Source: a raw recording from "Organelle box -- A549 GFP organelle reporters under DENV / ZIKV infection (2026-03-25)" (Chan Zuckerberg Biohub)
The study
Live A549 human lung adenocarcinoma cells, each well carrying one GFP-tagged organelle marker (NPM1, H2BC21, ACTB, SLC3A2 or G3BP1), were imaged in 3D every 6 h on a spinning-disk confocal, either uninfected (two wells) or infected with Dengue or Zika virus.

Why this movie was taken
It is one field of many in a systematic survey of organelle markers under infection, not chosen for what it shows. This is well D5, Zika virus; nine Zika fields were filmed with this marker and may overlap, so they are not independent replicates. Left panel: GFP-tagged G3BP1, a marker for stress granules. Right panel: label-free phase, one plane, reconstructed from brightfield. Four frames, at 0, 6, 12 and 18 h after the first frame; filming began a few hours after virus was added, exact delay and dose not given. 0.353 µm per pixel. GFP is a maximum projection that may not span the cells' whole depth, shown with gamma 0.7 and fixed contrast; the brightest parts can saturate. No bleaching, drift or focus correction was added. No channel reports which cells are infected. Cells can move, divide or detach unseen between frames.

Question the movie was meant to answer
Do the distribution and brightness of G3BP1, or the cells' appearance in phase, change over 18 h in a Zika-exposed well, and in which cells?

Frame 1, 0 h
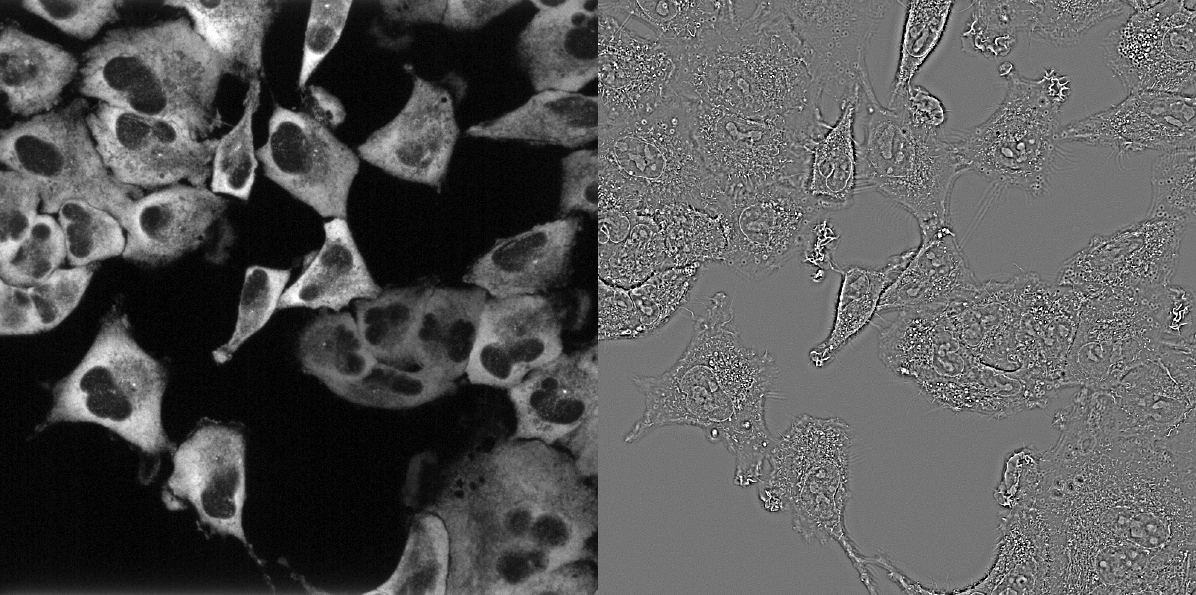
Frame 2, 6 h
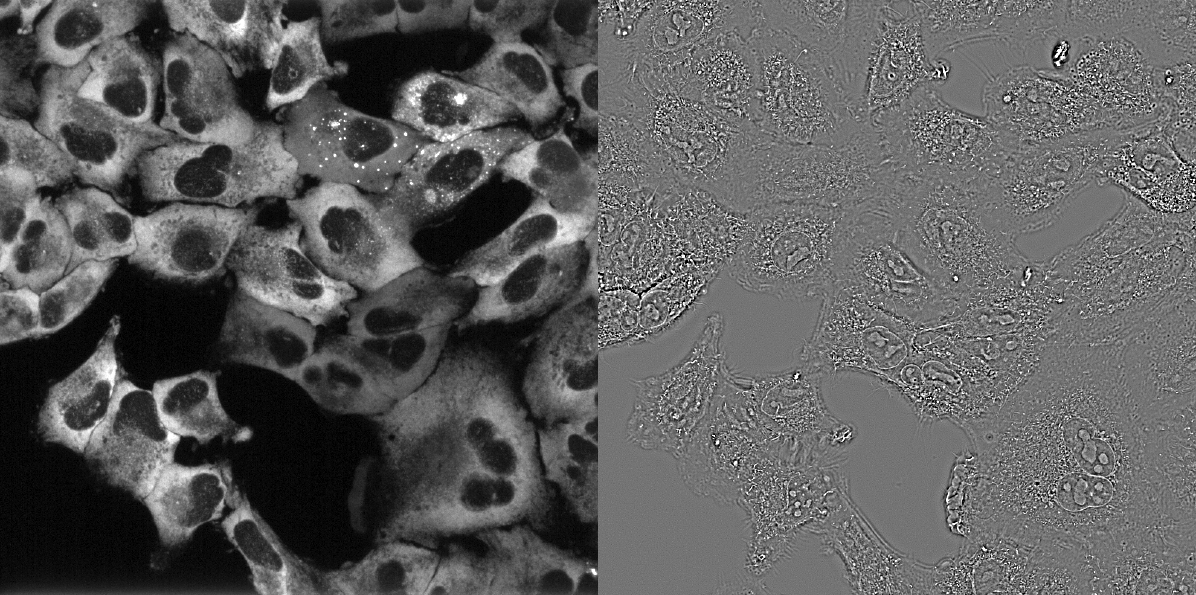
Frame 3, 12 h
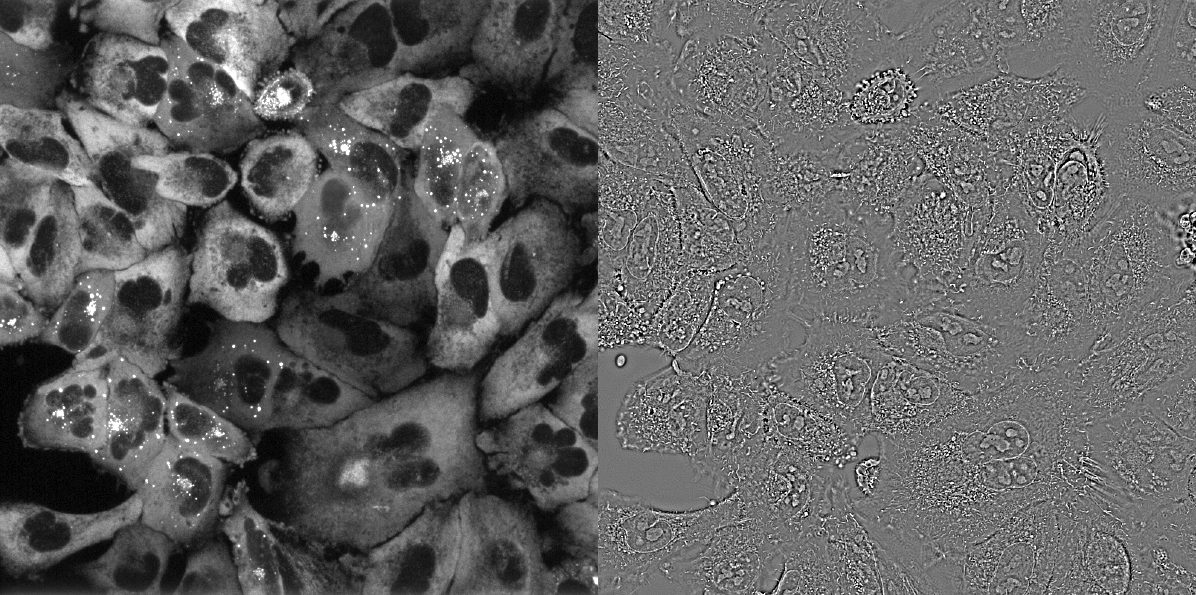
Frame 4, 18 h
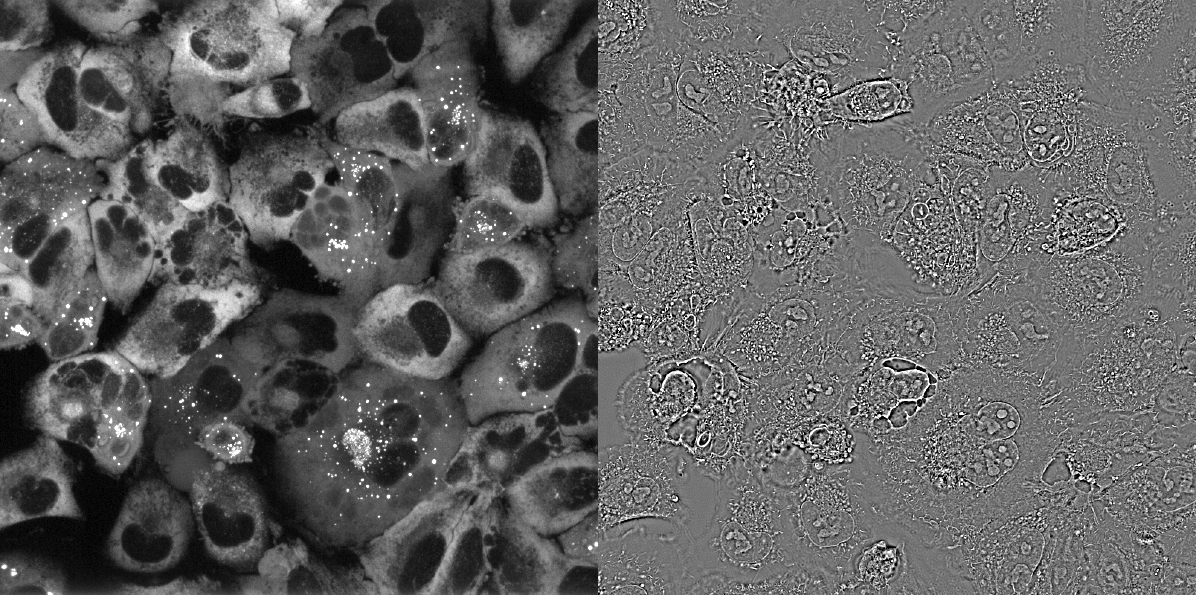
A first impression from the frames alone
Two adjacent dim cells seem to follow different courses: one keeps granules, the other goes from a few round compartments to extensive vacuolation. Seen: at 12 h a dim cell with discrete granules abuts a dim cell that has a few small round G3BP1-excluding compartments, a pale patch and no clear granules. At 18 h, in the same arrangement, a dim granule-bearing cell abuts one filled with vacuoles around a pale juxtanuclear patch. Inference: if these are the same two cells, the compartments at 12 h were early vacuoles rather than micronuclei, and the vacuolating cell showed no clear granules at any sampled time. That weakens the idea that vacuolated cells are simply former granule cells. It would suggest neighbours with similar reporter levels can commit to different responses. Identity across 6 h is likely from position and dimness but not proven.

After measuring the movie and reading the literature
Neighbouring Zika-exposed cells: granules versus large holes
In a Zika-exposed well, one of two touching cells carried bright G3BP1 granules at two time points, while its neighbour showed no clear granules at any of three time points and ended up full of large holes; but 3 of 15 hole-filled cells followed back 6 h had granules first, so the two states are not separate fates.

What could not be tested comes first. No channel shows infection, granule type or vacuole origin; frames are 6 h apart; and synthetic granules placed in the cell of interest were recovered 100/100 at four times its cytoplasm but only 25-30/100 at twice and 0/100 at once. "No granules" here means no bright ones at the sampled times.

Within that limit the observation is real. At 12 h two dim, touching cells differ: the left has granules, the right has G3BP1-free bodies and a pale patch; at 18 h the left keeps granules and the right is filled with large chambers. Strong spots are 0, 9, 13 on the left and 0, 0, 0 on the right at 6, 12 and 18 h. One border spot at 12 h is unassigned, and weaker thresholds give spots in the right cell that rise to 13-36 at 18 h, most likely void edges.

The right cell is probably one cell throughout: a second small nucleus-like body, with nucleolus-like content in phase, is present at 6, 12 and probably 18 h. This corrects the first reading: the largest 12 h compartment is most likely that nucleus. Only smaller bodies, not seen at 6 h, are candidate early vacuoles. Extra round nuclear bodies are common in uninfected cells too.

Do neighbours commit to different responses? Only the weaker statement survives. Among 15 hand-picked vacuolated cells or pairs in three Zika fields with a 12 h position assigned, 11 had no strong spots at 12 h, 3 had granules and 1 was ambiguous. Several links are uncertain and selection was not blinded. Two granular ones lost spots while vacuolating (5 to 0, 17 to 6), and one kept them (6 to 17). At 18 h strict counts in five cells are contaminated by rims. So not every vacuolated cell visibly had granules 6 h before, but granules and vacuoles are not exclusive and granules can fade within one interval. Two uninfected fields show neither feature to this degree by eye. All Zika fields come from one well.

The best account is heterogeneity in two known responses; infection timing, or one cell being uninfected, would do equally well. The nearest opened paper, PMC10830107, reports stress granules in 10% of ZIKV-infected A549 cells at 24 h (RNase L-knockout in the legend). ZIKV-induced ER-derived vacuolation is established. The dataset has no paper. The joint live view of both features was not found in a limited search. Projection could miss granules outside its depth, but phase shows the chambers independently. Imaging every 10-15 min with nuclear, ER and infection reporters would decide it.

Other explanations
1) One sequence at different stages: granules form, then fade as vacuoles appear, and the right cell's granules fell between frames. For: K and I, a check images, 6 h gaps. Against: right cell had no bright granules at three times, including 12 h when small voids were just present; 11 of 15 vacuolated cells had none at 12 h. About 30% for this pair (can overlap the best explanation).
2) One cell uninfected, or infected at a different time. Consistent with everything; untestable without an infection channel. About 30-40% contributes (inference).
3) Cells swapped or replaced. Against: second nuclear body at 6, 12 and probably 18 h, same neighbours and dimness. About 7%.
4) Compartments are nuclear lobes or micronuclei. Common in uninfected cells. Likely (80-90%) for the largest 12 h body; about 5% for the 18 h chambers, which in phase are bright-rimmed, lack nucleoli and lie outside the nucleus.
5) The 18 h chambers are fluid pockets outside a shrinking cell. For: peripheral, thin septa. Against: GFP rim around them; similar chambers inside other cells. About 15%.
6) The right cell has only faint or out-of-range granules. For: spike-in limit, projection may miss depth. Against: none obvious by eye while the neighbour's show. About 15%.

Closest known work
Nearest opened: PMC10830107: A549 (RNase L-knockout in the figure legend), ZIKV, fixed at 24 h; 10% of infected cells had stress granules, nearly all with p-eIF2alpha; states that wild-type A549 make RNase L bodies rather than stress granules on dsRNA. Differs: no tracking, no vacuoles in passages read.
PMC6613768 (opened): Huh7, ZIKV; 1-25% of untreated infected cells had granules depending on marker. Differs: no vacuoles or live imaging in passages read.
PMC6971992 (opened): review; ZIKV gives ER-derived vacuoles and paraptosis-like death by time-lapse and EM, citing Monel et al. 2017 EMBO J (not opened). Differs: granules not scored in vacuolated cells in passages read.
PMC7508361 (opened): vacuolation in infected human myoblasts. Differs: no G3BP1 in passages read.
PMC8177694 (opened): dengue-infected A549 differ cell to cell in RNase L activation. Differs: fixed RNA FISH.
PMC7008361 (not opened, abstract): RNase L-dependent bodies distinct from stress granules.
Left as new: only the joint live view of granules and vacuoles in the same cells, in one well.

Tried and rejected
Whole-field spot density at low thresholds: dominated by texture (39.9 per 1000 um2 in the main movie at 0 h, 37.5 at 18 h), not used; the >40 threshold gives 2.7 to 6.8 in the main movie and 0.7 to 0.4 in uninfected1_8.
Strict automatic count at 18 h in vacuolated cells: void rims give false spots, so automatic granule-by-vacuole scoring is unreliable at 18 h.
Field overlap: best patch correlation 0.62-0.75, no obvious duplicate, but a coarse test.
Not done: blinded scoring, cell counts in controls, finer tracking, infection or ER staining.
Projection: a maximum projection should not hide a bright granule within its depth, but may miss granules outside it and overlay a neighbour's granule at the border; reduced size and 8-bit depth can lose faint ones. The voids are also seen in independent phase.

